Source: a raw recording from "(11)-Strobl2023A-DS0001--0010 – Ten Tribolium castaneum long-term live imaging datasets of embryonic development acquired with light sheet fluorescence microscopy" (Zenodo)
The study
The authors film ten untreated transgenic red flour beetle embryos during blastoderm formation by digitally scanned light sheet microscopy, from one direction. Six express mRuby2-tagged alpha-tubulin alone; four also express the nuclear marker H2B-mEmerald.

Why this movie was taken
It is one recording of the collection, made to document tubulin in normal early development. It shows one living, dechorionated embryo of the Ub alpha-tubulin-mRuby2 #2 line (homozygous, inferred), with no treatment or stimulus. Grey is mRuby2-tagged alpha-tubulin (microtubules and free tubulin), polyubiquitin promoter; nuclei are not labelled separately. Single panel, z maximum projection, so depth is lost. 41 frames, 6 min apart, 0 to 240 min; start about 15-16 h after egg laying (mostly at 20 C). About 1.29 µm per pixel. The long axis is vertical; which end is anterior and which side faces the camera are unknown. The preview was intensity-adjusted, possibly per time point, so brightness is not quantitative. The right side is dimmer, probably from one-sided illumination. Bright stationary specks are probably leftover autofluorescent chorion. Title strip cropped; time stamp and scale bar blacked out.

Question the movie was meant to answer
How does the tubulin signal near the embryo surface change in arrangement and number of structures over these 4 h?

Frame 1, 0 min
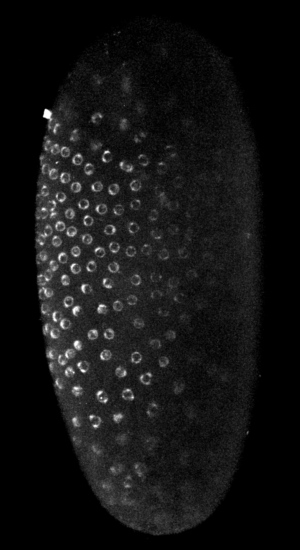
The embryo is a syncytium: many nuclei share one yolk-rich cytoplasm, without membranes separating them. In insects such as Tribolium, each nucleus travels with its own cytoplasm, centrosomes and microtubules as an energid. Energids multiply inside the egg, move to the surface, and divide there in near-synchronous rounds until membranes enclose them as cells. The labelled tubulin follows this cycle: in interphase the intact nuclear envelope should exclude it, while in mitosis it assembles into spindles. Over four hours the movie can therefore show both division cycles and the increase in energids without a nuclear marker.

At present energids already populate the surface over the middle of the egg. Roughly a hundred are separated by wide stretches of dim cytoplasm, and no cell outlines appear, which fits an early syncytial blastoderm. Most have a dark centre ringed by tubulin, indicating intact nuclei in interphase or early prophase. Several rings carry brighter patches, sometimes at opposite sides, especially toward the narrower end; these are probably centrosomal asters, so some nuclei may be preparing to divide. Near both poles the energids are sparse and hazy, probably because they lie deeper and are still arriving. Fading toward the poorly lit side cannot be read as missing nuclei.

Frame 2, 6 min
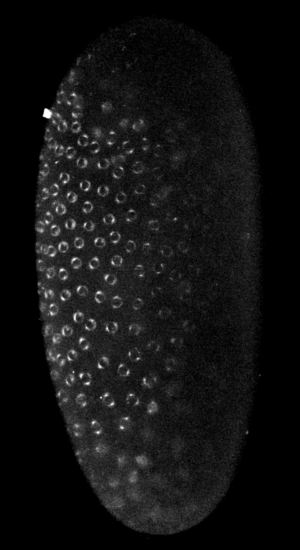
Many energids are probably approaching mitosis in broad synchrony. Tubulin is now concentrated in two caps or spots on opposite sides of many rings, where at 0 min it was more even or one-sided. This strengthens the centrosome reading: duplicated centrosomes have probably moved apart around the nucleus and are gathering more microtubules. Nuclear centres stay dark, so the envelopes still seem to exclude tubulin. No spindles and no general doubling are evident, so this fits prophase rather than division.

The energids have also moved. Judged from the preserved pattern of neighbours, those in the half toward the broader end shifted poleward by one to two nuclear diameters, less near mid-egg, while those toward the narrower end moved slightly the other way. New rings now occupy the margin nearer the broader pole, so spreading along the surface helps populate it. Flow of the shared cortical cytoplasm could carry neighbours together like this, perhaps with microtubule forces spacing them; tubulin alone cannot distinguish these.

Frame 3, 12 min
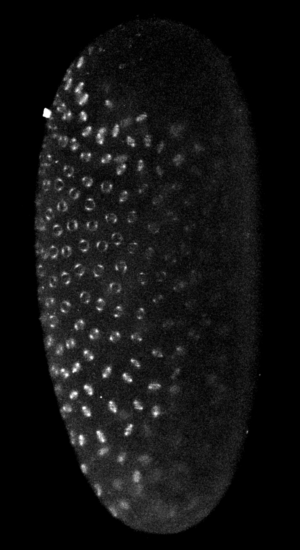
The energids are now entering mitosis in a graded order, from both polar sides toward mid-egg, so the "broad synchrony" I described is really a pair of converging waves. In the zones nearer the poles, rings have become compact, bright bipolar spindles, consistent with metaphase. Next to them, energids have two strong poles with tubulin filling the formerly dark centre, which fits prometaphase: the nuclear envelope has become permeable or broken down and microtubules have entered. Mid-egg energids keep dark-centred rings, still prophase-like. Many spindles show both poles side by side, so they lie roughly parallel to the surface, which would keep both daughters there.

No clearly separated daughter pairs are visible, so number has not yet doubled. In Drosophila, Cdk1 activity spreads similarly through shared cytoplasm; a wave like that, or local timing differences, could explain this gradient.

Energids also keep spreading poleward, with spindles now reaching the margin near the narrower pole.

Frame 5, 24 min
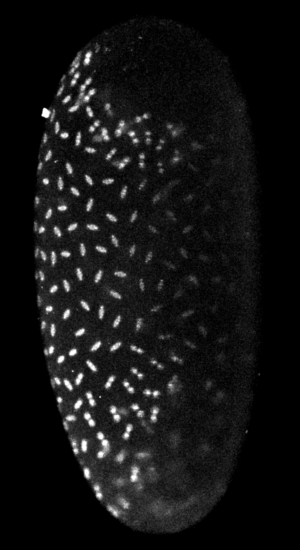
The mid-egg energids have completed mitotic entry, and those nearer the poles are now separating their chromosomes. By 18 min the last dark-centred rings at mid-egg had already become compact bipolar spindles, so nuclear entry of tubulin and spindle assembly took 6 min or less and the two entry waves met within one frame. By 24 min mid-egg spindles are still single, consistent with metaphase, while toward both poles many have split along their length into two tubulin masses with a dim gap, fitting late anaphase or telophase, with microtubules gathered around each pole. Mitotic exit therefore repeats the order of entry, about 12 min later, as expected if each nucleus runs a similar timed programme once triggered, probably Cdk1 activation followed by APC/C-driven cyclin loss.

The front is not purely axial: at the same level along the egg, energids away from the well-lit margin have divided while those beside it remain single spindles.

Daughters lie side by side along the surface, supporting the earlier spindle-orientation reading. Local doubling has begun, but daughter nuclei have not visibly re-formed. Neighbours have drifted at most about one nuclear diameter poleward.

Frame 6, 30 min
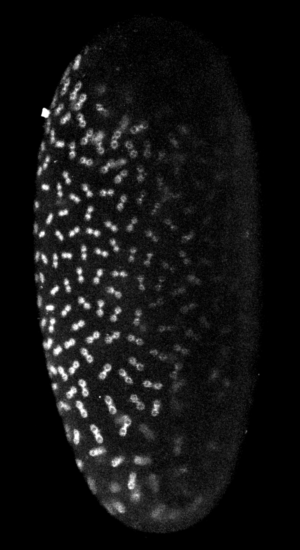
The division wave has now crossed mid-egg, and energids nearer the poles are rebuilding nuclei while mid-egg finishes separating its chromosomes. Almost every clear spindle has become a pair, so local nuclear number has roughly doubled. On both polar sides each daughter has a small dark centre ringed by tubulin, consistent with re-formed envelopes excluding it, though compact chromatin alone could also do so. Mid-egg daughters remain mostly solid, as in anaphase or early telophase, so mitotic exit still trails there.

Sisters stay joined by a tubulin bridge, probably the central spindle remnant. They have moved apart by roughly a quarter, which spindle elongation or pushing asters could cause.

The neighbour pattern in both halves has now shifted toward mid-egg, by about one daughter diameter or more, reversing the earlier poleward spread. Drosophila syncytial nuclei show similar back-and-forth motion, driven by cytoplasmic flow or spindle and aster forces; a comparable mitosis-linked mechanism is plausible here.

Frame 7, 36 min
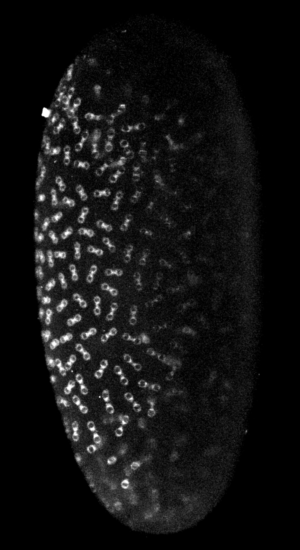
Mid-egg energids are now rebuilding their nuclei too. The daughters that were solid tubulin masses at 30 min have become rings with dark centres, so the change took about 6 min or less. Centres also look wider in daughters that had rings earlier, which favours re-formed, swelling nuclei over compact chromatin alone. Chromosome decondensation and nuclear import probably drive that growth while the envelope keeps tubulin out.

Sisters are still joined and somewhat farther apart. Tubulin is concentrated on their facing sides and along the bridge, in places brightest midway, as expected for overlapping microtubules of a central spindle that may still be pushing them apart. No cell outlines appear between them, consistent with nuclear division without cytokinesis.

The neighbour pattern still converges on mid-egg, by just under one daughter diameter and about half as fast as in the previous 6 min, and mid-egg pairs have also shifted about as far toward the well-lit margin. Cortical flow could do this, but slight egg rotation is not excluded. A few hazy tubulin masses beside the surface pairs are probably deeper energids.

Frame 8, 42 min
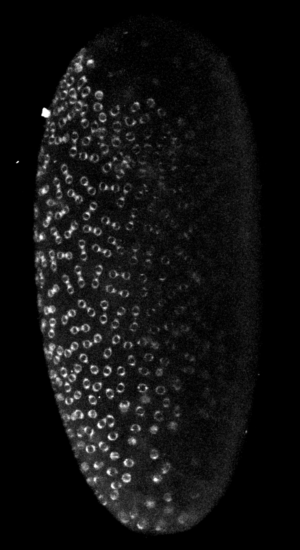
The surface energids are now separating into independent units, entering interphase from the polar sides first. In both polar-side zones most tubulin bridges have gone, leaving single dark-centred rings, while many mid-egg sisters remain joined by thinner links, often with a gap midway. Central-spindle microtubules are probably depolymerising, and with no cytokinesis to complete, sisters simply drift apart. The rings have widened slightly, fitting continued nuclear growth, and spacing is becoming more even, as expected if neighbouring asters repel each other.

Toward the narrower end, some rings already carry tubulin on two opposite sides instead of mainly on the sister-facing side. Separating duplicated centrosomes could explain this, although residual bridge microtubules may contribute.

Poleward spread has resumed: neighbour groups have moved away from mid-egg by about one to one and a half nuclear diameters in both halves. Mid-egg pairs have also returned from the well-lit margin by about as much as they approached it, which argues against a steady rotation of the egg. Rings or hazy energids now approach the narrower tip. This outward return strengthens the link between cortical movement and the division cycle.

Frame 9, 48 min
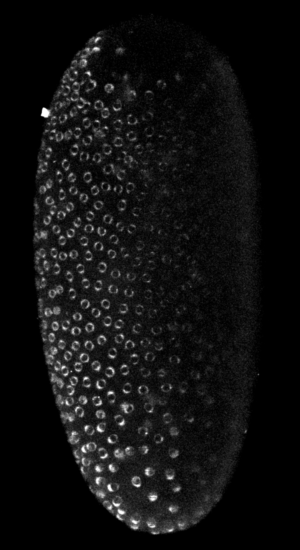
The surface energids are now all in interphase, and mid-egg has caught up with the polar sides. The bridges that still joined mid-egg sisters at 42 min are gone, leaving single dark-centred rings whose spacing is more even, with few obvious sister pairs. Central spindles have probably depolymerised, and repulsion between neighbouring asters would even out the array without any membrane between nuclei. There is no sign of another division, so the new surface coverage comes from spreading and perhaps arrivals from below.

Over most of the egg the neighbour pattern has almost stopped, moving less than half a nuclear diameter. Spread now continues mainly in the outermost zones: recognisable groups near the broader tip advanced by about one diameter, and new rings line the narrower tip. Near the narrower end, many rings carry a tubulin crescent on the side facing the pole or egg margin. Centrosomes leading the nuclei could produce this, although curvature and projection may contribute. Two-sided rings persist but are not general, so the centrosome separation suggested at 42 min remains uncertain.

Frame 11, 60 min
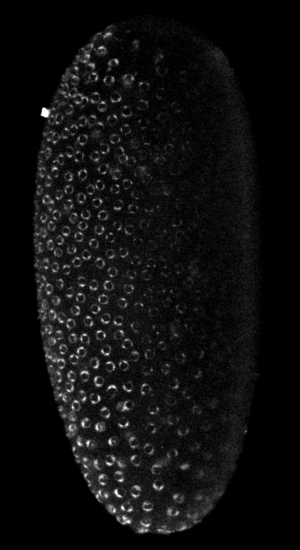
The surface energids remain in interphase, and their nuclei are probably still swelling through import: the dark centres are slightly wider, with no spindles or new sister pairs. Toward the narrower tip, several energids that looked filled or heavily capped at 48 min are now open rings. Because a mitotic nucleus would fill with tubulin instead, nuclear growth, or microtubules shifting from above or below the nucleus to its sides, fits better. More rings carry two separate bright patches, some still close together and others nearly opposite. Duplicated centrosomes starting to migrate apart could explain this, but single crescents persist, so preparation for the next mitosis is not yet general.

Poleward spread is now local. Energids nearest both ends advanced by just under one nuclear diameter, at a similar pace throughout the interval, while those farther inside the narrower half moved back toward mid-egg by up to about three quarters of a diameter, mostly before 54 min. The outward spread is thus followed by a partial recoil inside the array. The broader tip remains sparsely populated, with hazy energids probably still arriving.

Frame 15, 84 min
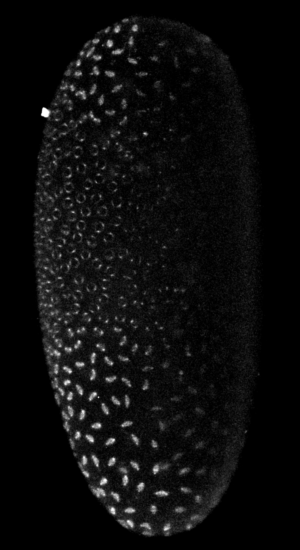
The next mitosis is sweeping in from both poles, repeating the earlier order. At 66 and 72 min most rings gained caps on two opposite sides, so centrosome separation did become general. Near both tips, tubulin then filled the dark centres and formed compact bipolar spindles within about 6 min, by 78 min. These have stayed single, consistent with metaphase, so surface number has not doubled again. First-round spindles appeared there at about 12 min, giving a cycle of roughly 65-70 min.

In the narrower half, the spindle front crossed about a seventh of egg length in the last 6 min and has gone nearly twice as far from its pole as the opposite front. Mid-egg energids remain prophase-like rings. A spreading Cdk1 wave or preset timing differences would fit; the repeat favours a consistent polar lead in this egg.

Energids at the narrower tip crept poleward, then stopped around spindle assembly, while those farther inside drifted toward mid-egg. Spindles now also occupy the formerly sparse broader tip.

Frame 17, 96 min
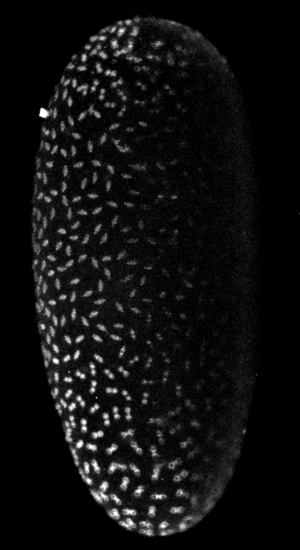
Chromosome separation is now following the second mitotic wave inward from both poles, while mid-egg energids hold at metaphase. The dark-centred rings that filled mid-egg at 84 min had nearly all become compact spindles by 90 min, the last stragglers beside the well-lit margin. This crossed about 40% of egg length in roughly 6 min, so mid-egg entered almost together.

By 96 min, spindles had split into joined pairs over about the outer third at the narrower end and outer fifth at the broader end. These limits nearly match the spindle fronts at 84 min, suggesting about 12 min from spindle assembly to anaphase, as expected if each energid probably runs its own timed APC/C-driven exit. Near the narrower tip, daughters already have small dark centres, probably re-forming nuclei, so surface number is doubling again from the ends.

In the narrower half, neighbour groups moved poleward by about one spindle length, mostly after 90 min, whereas the broader half hardly moved. Cortical flow could explain this.

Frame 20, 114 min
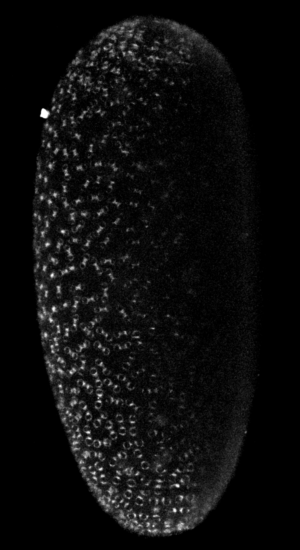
The surface energids have completed a second doubling, and those in the narrower half are already re-entering interphase. By 102 min many mid-egg spindles had split into joined pairs, but those beside the well-lit margin, which were the last to assemble, stayed single until about 108 min. Late entry thus again led to late exit, as individually timed exit predicts. Toward the narrower end, daughter nuclei meanwhile widened as dark centres, and tubulin concentrated on the bridges between sisters, probably in central spindles.

Between 108 and 114 min these bridges largely vanished over roughly the outer third or more at the narrower end, leaving single, more evenly spaced rings. Mid-egg sisters remain joined, so the polar lead persists. Near the tip, pairs visible at 96 min lost their links about 18 min later, much as in round one, which suggests a similar timed exit. Daughters toward the broader end are too crowded or blurred to stage.

In the narrower half, neighbours moved toward mid-egg until 102 min, by just under one nuclear diameter, then poleward by about two, mostly after 108 min; the broader half also spread poleward, by less than one. This repeats the first round's converge-then-spread sequence and supports a cycle-linked cortical movement.

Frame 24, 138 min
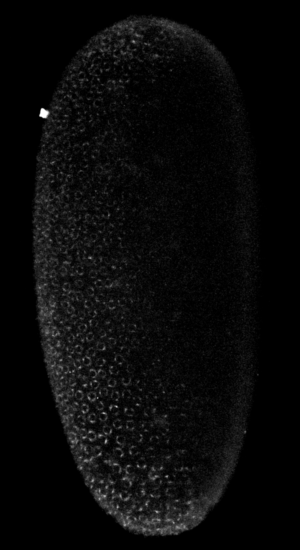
The surface energids have finished leaving their second mitosis and settled into a shared interphase. At 120 min joined sisters persisted mainly in mid-egg beside the well-lit margin; by 126 min those bridges were gone too, and dark-centred rings, now also resolvable toward the broader end, formed a denser, fairly even array. No spindles or cell outlines appear, so the embryo still looks syncytial.

The rings then widened slightly, fitting nuclear growth, while their tubulin became thinner and more broken against the surrounding cytoplasm. Perinuclear microtubules may be dispersing, though bleaching or focus could contribute. Paired caps are not yet general about 60 min after the first second-round spindles, whereas they were at this stage last cycle, so interphase is probably lengthening, as in late Drosophila syncytial cycles (PMC8228447).

The neighbour pattern recoiled: energids inside both halves moved toward mid-egg by about one nuclear diameter, mainly at 120-126 min, and came nearly to rest by 132 min, while those near the narrower tip barely moved. Spread at bridge loss is therefore transient and followed by a partial return, as after the first mitosis, rather than a steady migration.

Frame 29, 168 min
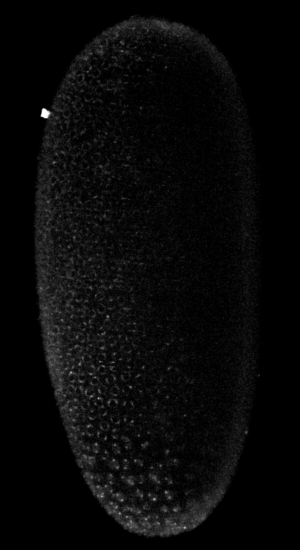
The third mitosis at the surface is beginning at the narrower end, ending the prolonged interphase. Until 150 min the energids there stayed mostly broken, dark-centred rings; by 162 min more carried tubulin on two opposite sides, fitting centrosomes separated for prophase. Within the next 6 min, those over roughly the outer sixth of the egg filled with tubulin around two bright poles, as in prometaphase after the envelope becomes permeable. Just inside this front, rings keep dark centres and opposed caps, so the change is again graded, and no daughter pairs have formed.

Comparable filling began near 78 min last round, so this cycle took about 90 min against roughly 65-70 before, confirming the lengthening. Slower Cdk1 activation, as in late Drosophila syncytial cycles, probably explains it.

No matching spindle zone is evident toward the broader end, where crowded rings persist, so the narrower end probably leads alone so far. Energids inside the narrower half drifted under one nuclear diameter toward mid-egg.

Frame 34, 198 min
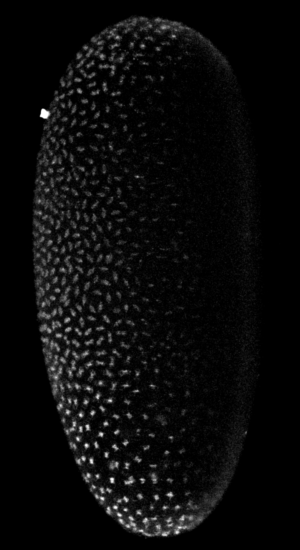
The third mitosis has swept the surface as a slower wave, and nuclear number is doubling again behind it. Compact spindles filled roughly the outer quarter at the narrower end by 174 min and the broader tip by 180 min. The narrower-end front then advanced about a tenth of egg length per 6 min, passing mid-egg and closing the last gap within the broader half by 198 min. Entry thus took about 30 min, against about 12 last round. Drosophila waves also slow from one cycle to the next (PMC3813724), and Chk1 lengthens late interphases there (PMC8228447). A similar brake on Cdk1 is plausible here, although mechanical coupling between nuclei has been proposed as well, and tubulin alone cannot tell them apart.

Anaphase pairs appeared over about the outer quarter at the narrower end by 186 min and now exceed a third, so the 12 min from spindle to separation has barely changed: entry slowed, but exit timing did not. There, tubulin has condensed into bright, waisted bridges between sisters, probably central spindles. Splitting is probably starting at the broader tip, while energids between remain at metaphase.

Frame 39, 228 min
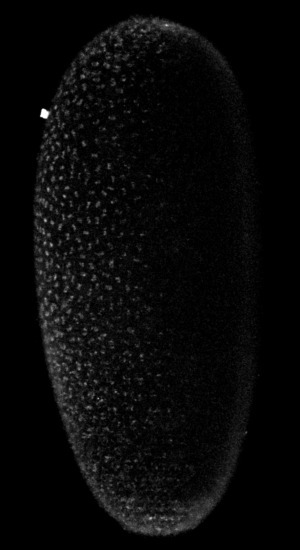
The surface energids are now completing a third doubling and leaving mitosis in the order they entered. By 210 min those over roughly the outer third at the narrower end had gone from single waisted bridges to close-set paired bars or small crescents, while mid-egg spindles, still single at 204 min, were only just splitting into two lobes. The bars are probably tubulin on the facing sides of sisters whose central spindle is coming apart in the middle. By 216 min almost all mid-egg spindles had become compact bridges, and by 228 min many in the broader half showed paired bars too. The last spindles to form split about 12-18 min later, so the long entry wave is passed on as a long exit wave, as individually timed exit predicts.

Toward the narrower end, small broken rings had formed by 222 min and then faded into a fine, crowded mesh, fitting re-formed nuclei whose spindle microtubules have dispersed, although brightness is unreliable. No cell outlines are resolved, but at this contrast early membrane enclosure cannot be excluded.

From 198 to 216 min the neighbour pattern in the narrower half moved poleward by about 15 µm, roughly two spindle lengths, then stopped and edged back, while the broader half moved much less. Cortical displacement thus accompanied this mitosis too, although in one half only.

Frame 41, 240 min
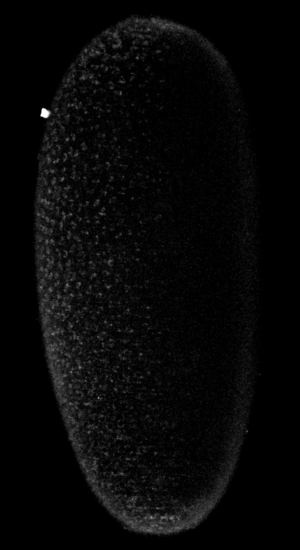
The surface energids have nearly finished their third mitotic exit, and the last ones, in the broader half, are now entering interphase. Compact bridges and paired bars there loosened into separate crescents by 234 min, and by 240 min most had become faint arcs or small broken rings. The fine mesh that first appeared near the narrower end has meanwhile spread past mid-egg, so exit still follows the order of entry. Central spindles are probably depolymerising while tubulin returns to a diffuse pool and shorter microtubules around re-formed nuclei. The loss of compact shapes supports this better than the dimming, which display scaling, bleaching or focus could cause.

No new spindles appear. Each round doubles the energids that divide, but spreading thins them out: in fixed areas of the lit surface, spindle numbers rose only about 1.5-1.75-fold from each mitosis to the next. Local packing has therefore probably risen about five- to sixfold rather than eightfold, leaving smaller, closely packed units. Such crowding typically precedes cellularisation in insects, but no cell outlines are resolved, so whether membranes are closing remains unknown.

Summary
The embryo is a syncytium in which energids, nuclei with their own centrosomes and microtubules, divide in shared cytoplasm. In interphase, tubulin surrounds each nucleus. At mitotic entry it fills the nuclear space and builds a spindle, then a bridge between sisters, before a new nucleus excludes it again.

Three rounds swept the surface, probably the tenth to twelfth synchronous divisions, since the recordings reportedly start just before the tenth; Tribolium blastoderm formation includes a twelfth division wave (PMC12705995). Spindles first formed at 12-18 min, pairs were widespread by 30 min and interphase was general by 48 min. Energids meanwhile spread into the sparse polar regions. The second spindles formed at about 78-90 min and split by 96-108 min; interphase was general by 126 min. The third began near the narrower end at about 168 min, reached the last energids near 198 min and was nearly finished by 240 min.

Cycles lengthened everywhere, from about 66-72 to 90-108 min depending on position, and also in three sister recordings. Slower Cdk1 activation probably explains it; in Drosophila, late-cycle lengthening depends on Chk1 (PMC8228447). Cell outlines were never resolved, so cellularisation remains undetermined.

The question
The tubulin structures changed cyclically while becoming smaller, more numerous and more closely packed. Separate perinuclear rings (0 min) became spindles and then joined daughter pairs (30 min); more numerous rings covered much of the visible surface by 60 min, and a denser array followed by 138 min. After the third round, faint arcs and a fine mesh remained (240 min). Spindles shortened from about 15 to 12 to 9 µm over the three rounds.

Number can be followed locally. In one mid-egg area spindles rose from about 29 to 50 to 85, or 1.5-1.75-fold per round over the lit surface, less than doubling because energids spread poleward. With the third division, local packing probably reached five to six times the start. The dim side and projection prevent a total count. Fading of late structures cannot be read as tubulin loss.

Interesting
Mitotic entry slowed from about 12 to 30 min across the egg, yet spindle-to-anaphase time stayed about 12-18 min. Entry and exit may be controlled separately. Entry also slowed in two of three sister embryos, but hardly in the third. A Chk1-like brake or mechanical coupling between nuclei could be responsible, since Drosophila waves also slow with each cycle (PMC3813724). I am confident of the timing, not the cause; a Cdk1 sensor plus Chk1 knockdown would test it.

In this egg the polar regions divided before the middle, and the narrower end led the third round. This is not a fixed rule: in one sister the third wave began at mid-egg and reached the poles last. Low nuclear density can shorten syncytial cycles, as in a cricket (PMC9259616), but the crowded broader tip also preceded mid-egg here. H2B tracking of density against timing, or local nuclear depletion, could test it.

Neighbours moved with the cycle. Around each of the first two mitoses they went poleward, back toward mid-egg at telophase, poleward again at bridge loss, then partly recoiled; the third brought one poleward shift, in the narrower half. Sister embryos also showed brief shifts after mitosis, with differing directions, and Drosophila nuclei show a similar breathing motion (PMC3813724). Cortical flow or spindle forces could position energids. Confidence in the link is fairly high, in the cause low; multi-view tracking with yolk and actomyosin markers, plus myosin inhibition, would help.

